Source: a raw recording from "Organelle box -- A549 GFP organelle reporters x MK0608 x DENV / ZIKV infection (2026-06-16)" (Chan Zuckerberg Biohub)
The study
Live A549 human lung adenocarcinoma cells carry a GFP organelle marker and an mCherry virus reporter, with or without dengue or Zika virus, and with MK-0608 (blocks viral genome replication) or its solvent DMSO.

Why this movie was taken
It is one of 9 fields of the uninfected, 30 µM MK-0608 condition, a drug control for the dengue-infected wells; nobody chose it for what it shows. Top left: GFP-G3BP1, a stress granule marker. Top right: label-free phase, one plane. Bottom left: mCherry pAL40, a dengue infection sensor; from general knowledge, such sensors are anchored in the endoplasmic reticulum and move into the nucleus once cut by viral protease. Bottom right: merge, GFP green, mCherry magenta. Spinning-disk confocal, 0.353 µm per pixel, four frames at 0, 6, 12 and 18 h after the first. GFP is a maximum projection that may not span the whole cell depth. Fluorescence is reduced in size, at gamma 0.7, and the brightest parts can saturate; bleaching, drift and focus are uncorrected. Cells can move, divide or detach unseen between frames.

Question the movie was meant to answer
Without virus but with the drug, how do the G3BP1 marker, the sensor and the cells look over 18 h, and does anything change?

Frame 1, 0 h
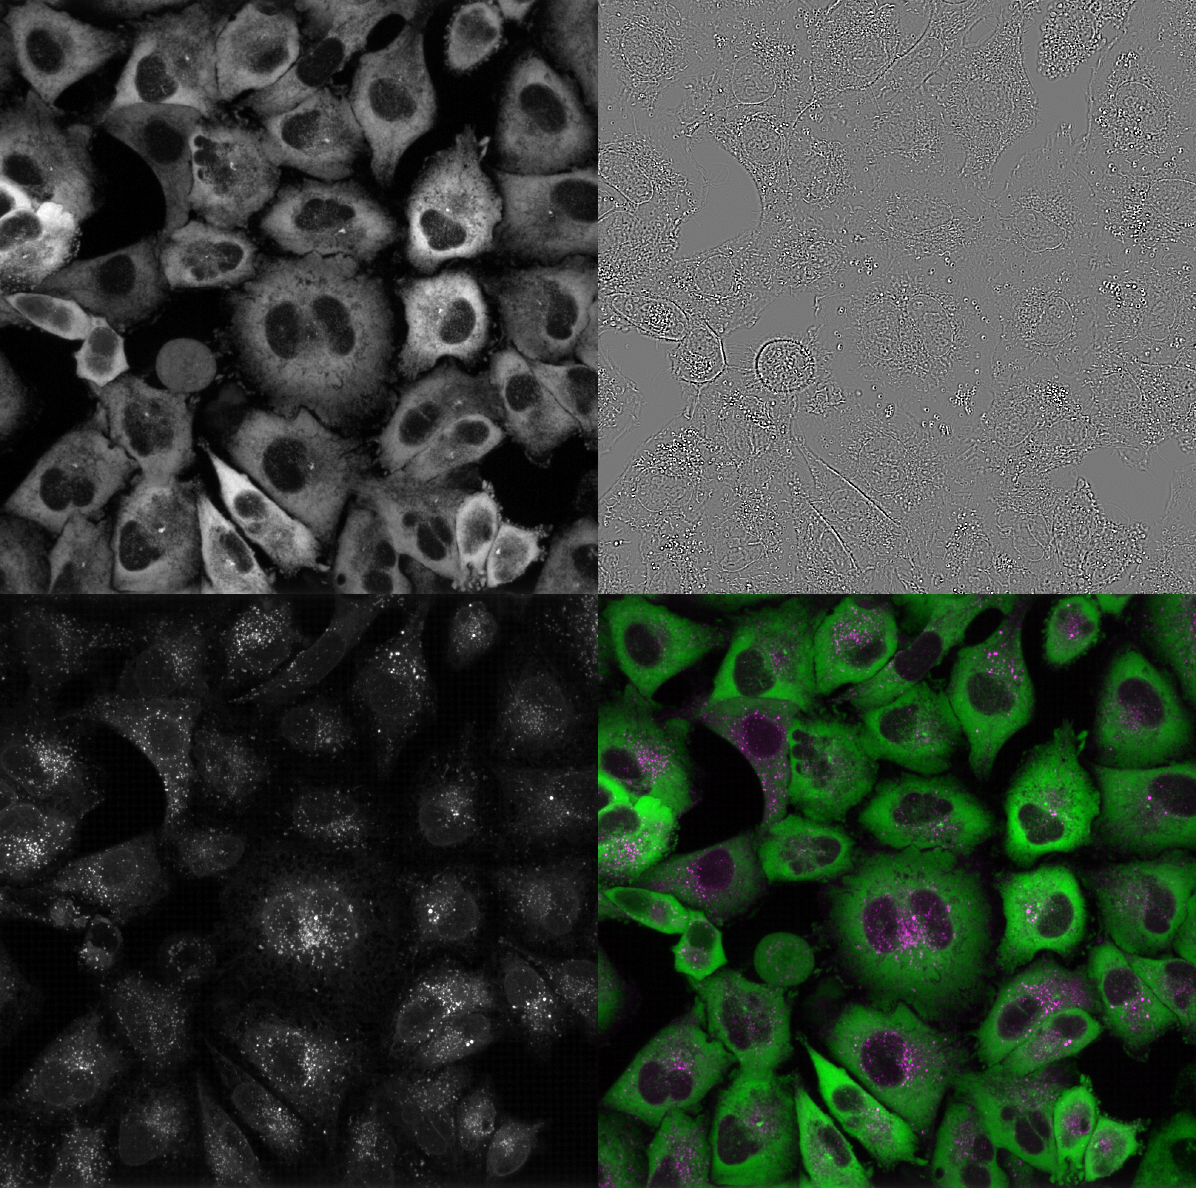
These A549 lung epithelial cells carry two reporters. G3BP1 is an RNA-binding protein that normally stays dispersed in the cytoplasm; in other work, stalled translation frees mRNA that helps it condense into stress granules. The dengue sensor should stay anchored at the ER until viral protease cuts it and releases mCherry to the nucleus. MK-0608, a nucleoside analogue, targets viral RNA synthesis, so without virus this field tests whether the drug, or time in culture, disturbs cells or reporters by itself.

At this point the cells show no widespread stress-granule response: G3BP1 fills the cytoplasm evenly and is largely excluded from nuclei, at levels that differ from cell to cell. A few cells hold one or several small foci beside the nucleus, which could be minor granules or local reporter aggregates.

The sensor looks uncut: a faint haze peaks as a rim around each nucleus, as expected for protein in the ER and nuclear envelope, and nuclei are no brighter than that rim. Bright puncta also cluster beside nuclei, probably mCherry surviving in lysosomes, where it resists acid and proteolysis (PMC3931630).

Most cells are spread, but several have lobed or multiple nuclei, including a very large binucleate cell, suggesting earlier faulty divisions; one frame cannot implicate the drug. One round, smooth cell has G3BP1 throughout, sensor puncta ringed around a clear centre, and retraction fibres holding it to the dish, so it is probably in mitosis with its envelope dissolved.

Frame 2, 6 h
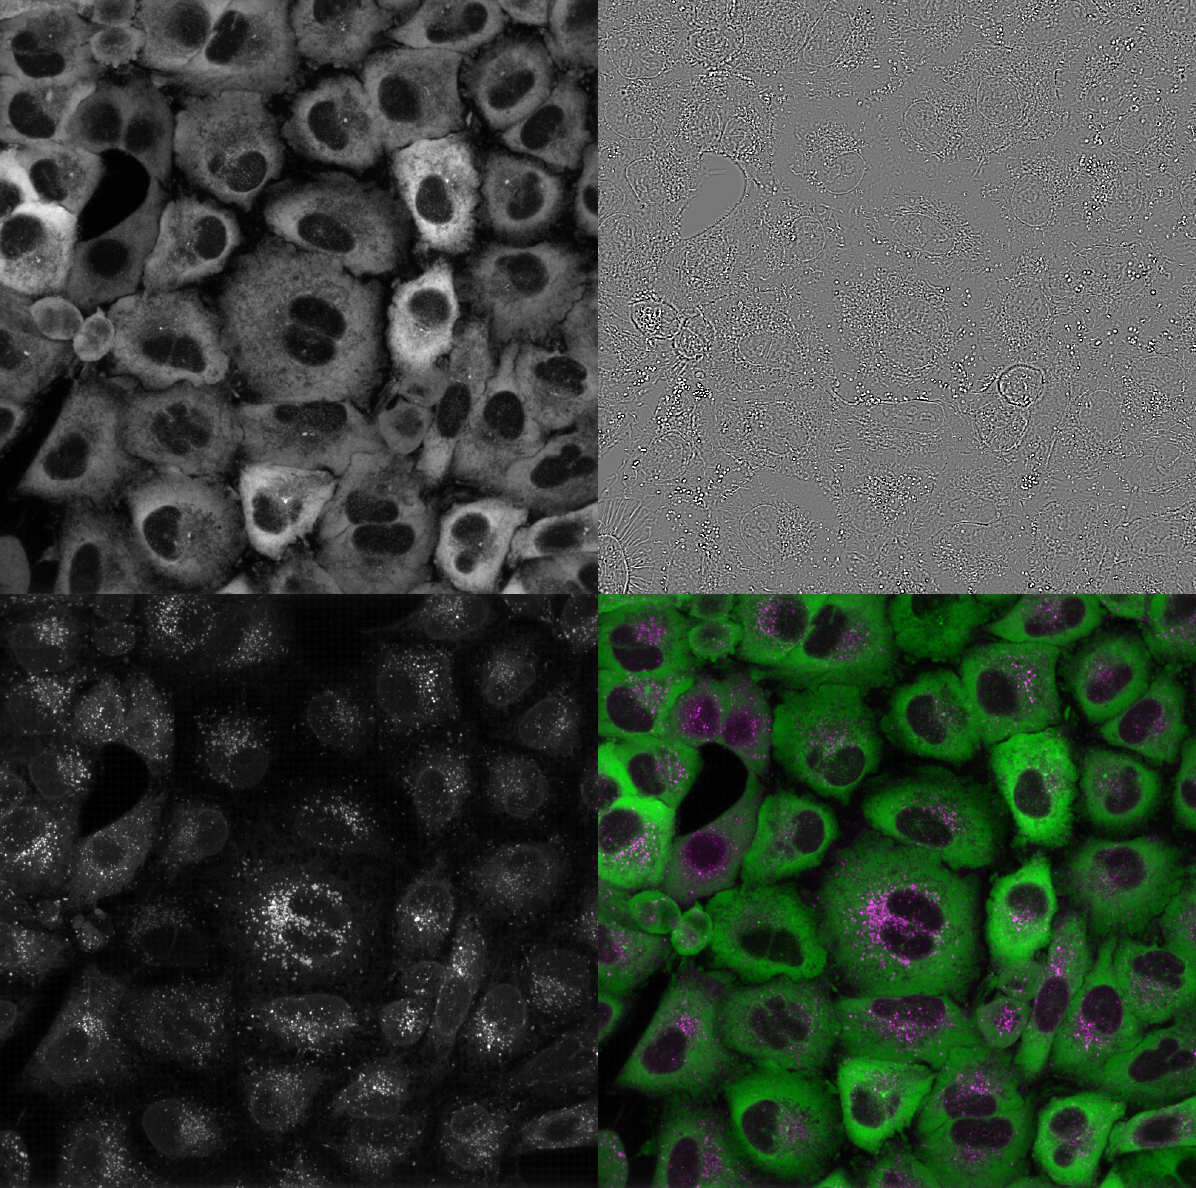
The cells keep moving, spreading and probably dividing without mounting a stress response, so six hours of drug brings neither translation arrest nor sensor cleavage into view. G3BP1 stays dispersed and outside nuclei, with only sparse foci, and the sensor keeps its rim around nuclei with no new nuclear accumulation.

Two cells with little G3BP1 but strong sensor bordered the crescent-shaped gap; the one along its upper curve has become two adjoining mononucleate cells with the same unusual reporter levels, probably its daughters. They and other neighbours have advanced into the gap and bare areas, so adhesion and motility still work.

In the giant binucleate cell, the nuclei have come together and turned, while the sensor puncta, earlier between and below them, form a denser cluster to one side. Dynein probably gathers these presumed lysosomes around a repositioned centrosome.

Where the round cell lay there is now a spread cell with two abutting nuclei and the same very weak sensor and moderate G3BP1, unlike most neighbours. It is therefore probably the same cell after mitosis with failed cytokinesis, though the division itself was unseen. Two small cells nearby have retracted and rounded, perhaps losing adhesion or dying; such isolated changes cannot be assigned to the drug.

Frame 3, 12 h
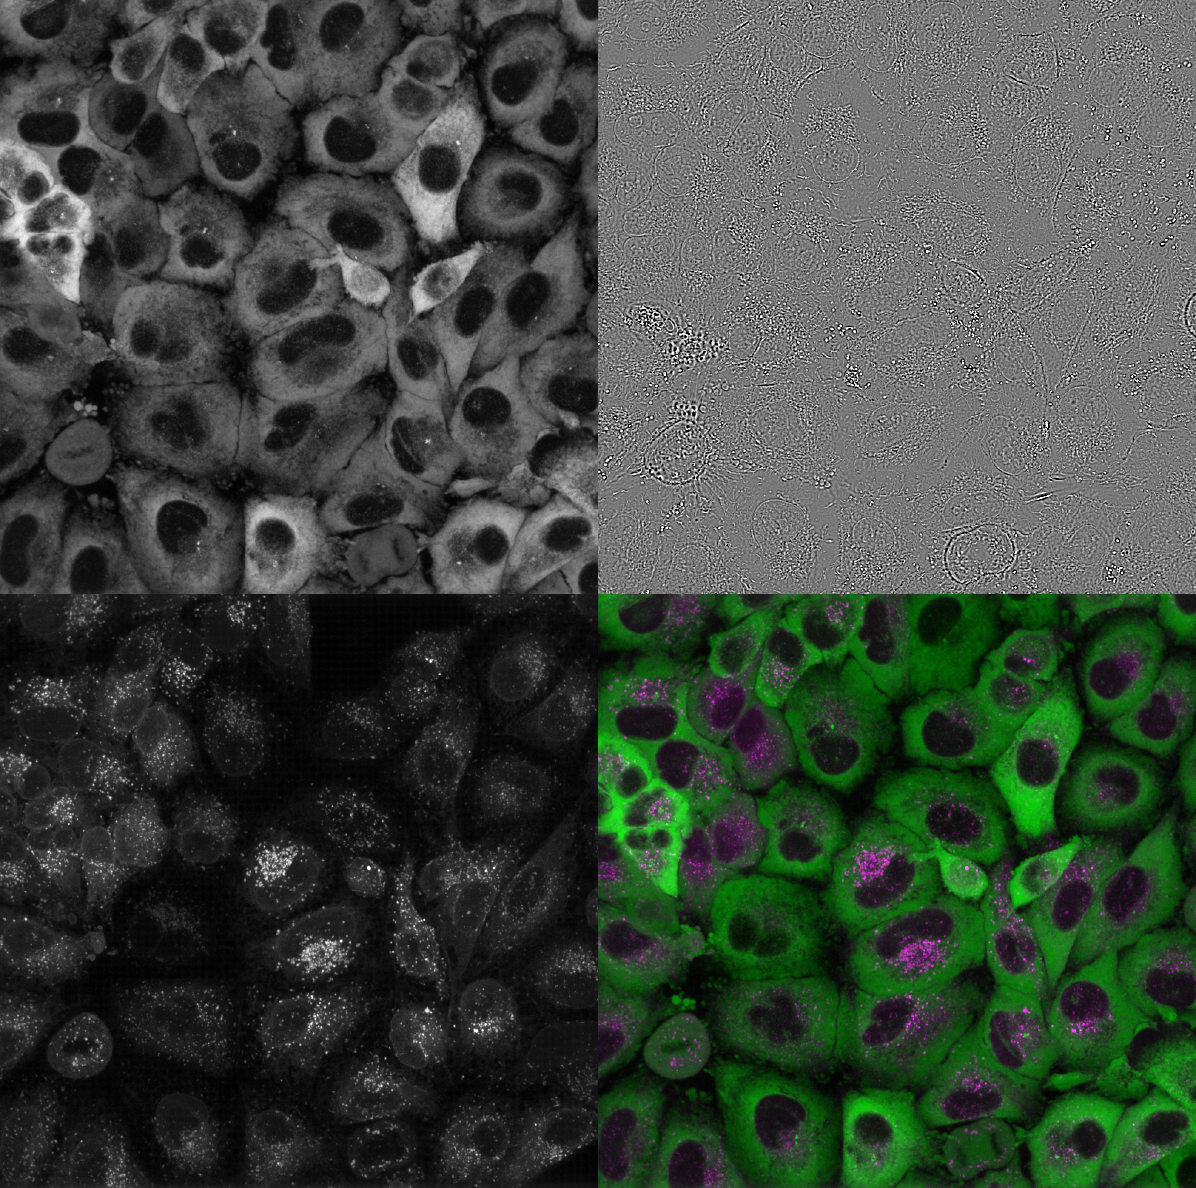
The population is cycling under MK-0608, so the drug does not block entry into mitosis. One rounded cell holds its chromosomes on a metaphase plate, seen as a bar excluding G3BP1, while another, slightly elongated, has two parallel plates and is in anaphase. G3BP1 fills the rest of both cells because the nuclear envelope has broken down.

The giant binucleate cell has apparently divided: two large mononucleate cells occupy its place, and each carries about half of the punctate sensor signal the giant held at 6 h, more than any neighbour measured. Its two chromosome sets probably pooled on one spindle, and the presumed lysosomes were shared almost equally. Two small G3BP1-rich cells are probably daughters of the lower of the two bright neighbours, which is gone.

The gap has closed, through division as well as spreading: the second weak-G3BP1, strong-sensor cell on its border is now two cells, probably daughters, so four such cells line its site. The G3BP1-rich patch on the opposite side has about doubled its area and now holds more, smaller cells, from division or arrivals. Some contain lobed or multiple nuclei, so segregation faults may persist, with no cause assignable.

The probable failed-cytokinesis cell keeps two nuclei. Where the two small rounded cells lay, granular fragments favour death of at least one. G3BP1 still shows only sparse foci, and mCherry shows no clear shift into interphase nuclei.

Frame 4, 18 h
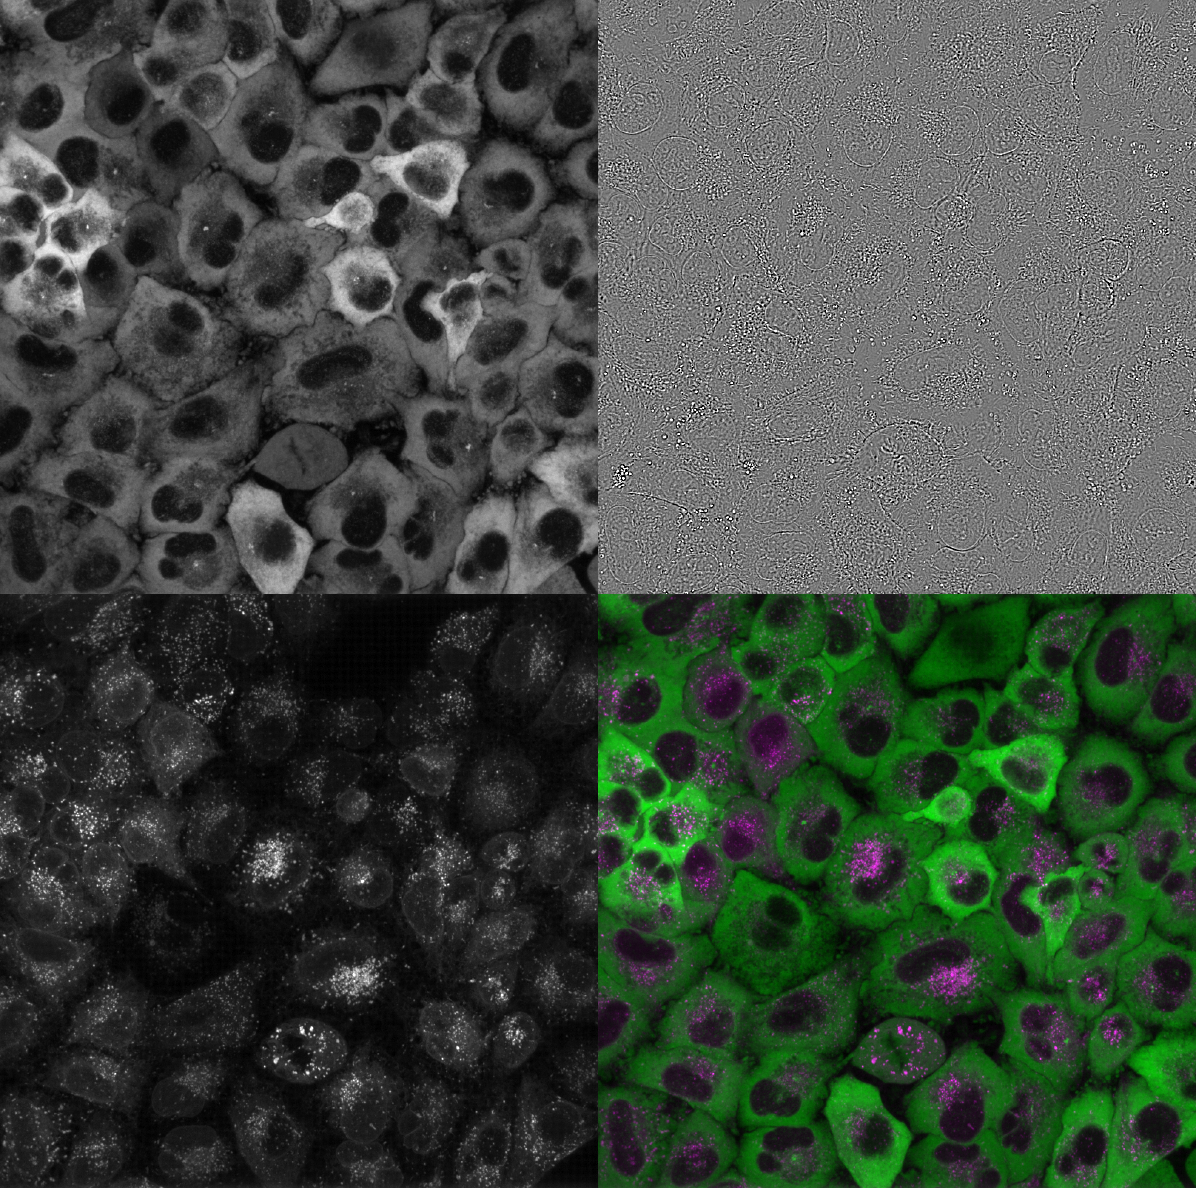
MK-0608-treated cells are still dividing at 18 h. Both earlier mitotic figures are gone and spread cells fill their places, so those cells probably finished division. A new large cell now holds a somewhat irregular metaphase plate, with coarse sensor puncta pushed outside the clear spindle region on either side; it probably arose from the lobed-nucleus cell that occupied this place at 12 h, so abnormal nuclei do not prevent mitotic entry. Two small neighbouring cells with compact, facing nuclei are probably new daughters.

The giant cell's two presumed daughters have flattened and kept their puncta clusters, and the probable failed-cytokinesis cell has stayed binucleate. The nearby G3BP1-rich group now numbers four instead of three. A spread bright cell sits where one small rounded cell was, so that cell may have respread after division, leaving the rounded one beside it without a clear origin; alternatively the rounded cell moved and the spread one is new.

G3BP1 remains dispersed with sparse foci, and nuclear mCherry stays slightly below that of the surrounding cytoplasm, as at the start, though sensor-poor cells could not report cleavage. Infected DMSO cells in this experiment show both responses by now, with nuclear mCherry roughly fourfold brighter and bright G3BP1 granules in some cells, so the flat readings here are meaningful. Lobed and multiple nuclei, sparse foci and sensor puncta also occur in uninfected DMSO fields, so none requires MK-0608, though small differences in their frequency remain untested.

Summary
Uninfected A549 cells under MK-0608 kept moving, dividing and filling space while both reporters stayed near baseline. G3BP1, which condenses with mRNA when translation stalls, remained dispersed in the cytoplasm from 0 to 18 h, apart from sparse foci. The sensor stayed as an ER-like haze with a rim around nuclei, plus puncta that are probably mCherry persisting in lysosomes. By 6 h one weak-G3BP1, strong-sensor cell bordering the main gap had become two, and by 12 h a second had too, so probable divisions as well as spreading closed the gap. A round cell at 0 h was probably in mitosis; a binucleate cell with matching reporter levels took its place and stayed binucleate. A metaphase and an anaphase cell at 12 h and another metaphase cell at 18 h show continued mitosis; G3BP1 filled these cells around the chromosomes because their nuclear envelopes had broken down. The giant binucleate cell was replaced by two large mononucleate cells by 12 h, probably its daughters. Cells rose from roughly 45 to 65 in view, counted by eye, and cover from about 82 to 96%. A few cells rounded or fragmented, and lobed or multiple nuclei were present throughout.

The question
The movie mostly answers it. All four frames show no widespread stress granules and no nuclear shift of the sensor: nuclear mCherry stays near 0.9 of the surrounding cytoplasm. Infected DMSO cells of the same experiment do show both, with the nuclear ratio rising to about 11 and bright granules in some cells, so the reporters can respond. Some weak-G3BP1 nuclei look mCherry-tinted in the merge from the start, in cells whose sensor is strong throughout. Cells change by spreading, closing the gap and dividing, with isolated rounding or death, so the drug is not broadly toxic here. Uninfected DMSO fields also show mitoses, filling of space, lobed nuclei, sparse foci and sensor puncta, so these do not need the drug. Six-hour gaps hide transient granules and mitotic duration, and a few fields from single wells cannot exclude subtle effects. Sensor-poor cells cannot report cleavage.

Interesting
1. The giant binucleate cell probably divided into two mononucleate cells between 6 and 12 h, as if both chromosome sets shared one spindle; in other work, some lines cluster extra centrosomes into a bipolar spindle after genome doubling (PMC11287020). I am fairly confident, but the division was unseen. Labelled histone and tubulin imaged every few minutes, plus DNA content measurements, would test this.

2. Sensor puncta cluster beside nuclei without virus or drug, and each presumed daughter of the giant holds about half of its 6 h punctate signal, suggesting that lysosomal cargo is shared through division. The equal split is measured, lysosomal identity a guess. LAMP1 co-labelling, and bafilomycin to block lysosomal acidification, would test it; puncta could otherwise confuse automated sensor scoring.

3. Reporter levels seem to be inherited. The weak-G3BP1, strong-sensor cells around the gap went from two to three to four while keeping that signature, and a G3BP1-rich patch beside them doubled its area between 6 and 12 h yet stayed largely granule-free. High G3BP1 may still be below its condensation threshold here, although overexpression can induce granules in other work. I am fairly sure of the weak-G3BP1 lineage, less of the bright patch, which cells may have entered from outside the field. Frequent tracking and an arsenite dose series, scored against G3BP1 level, would test both.

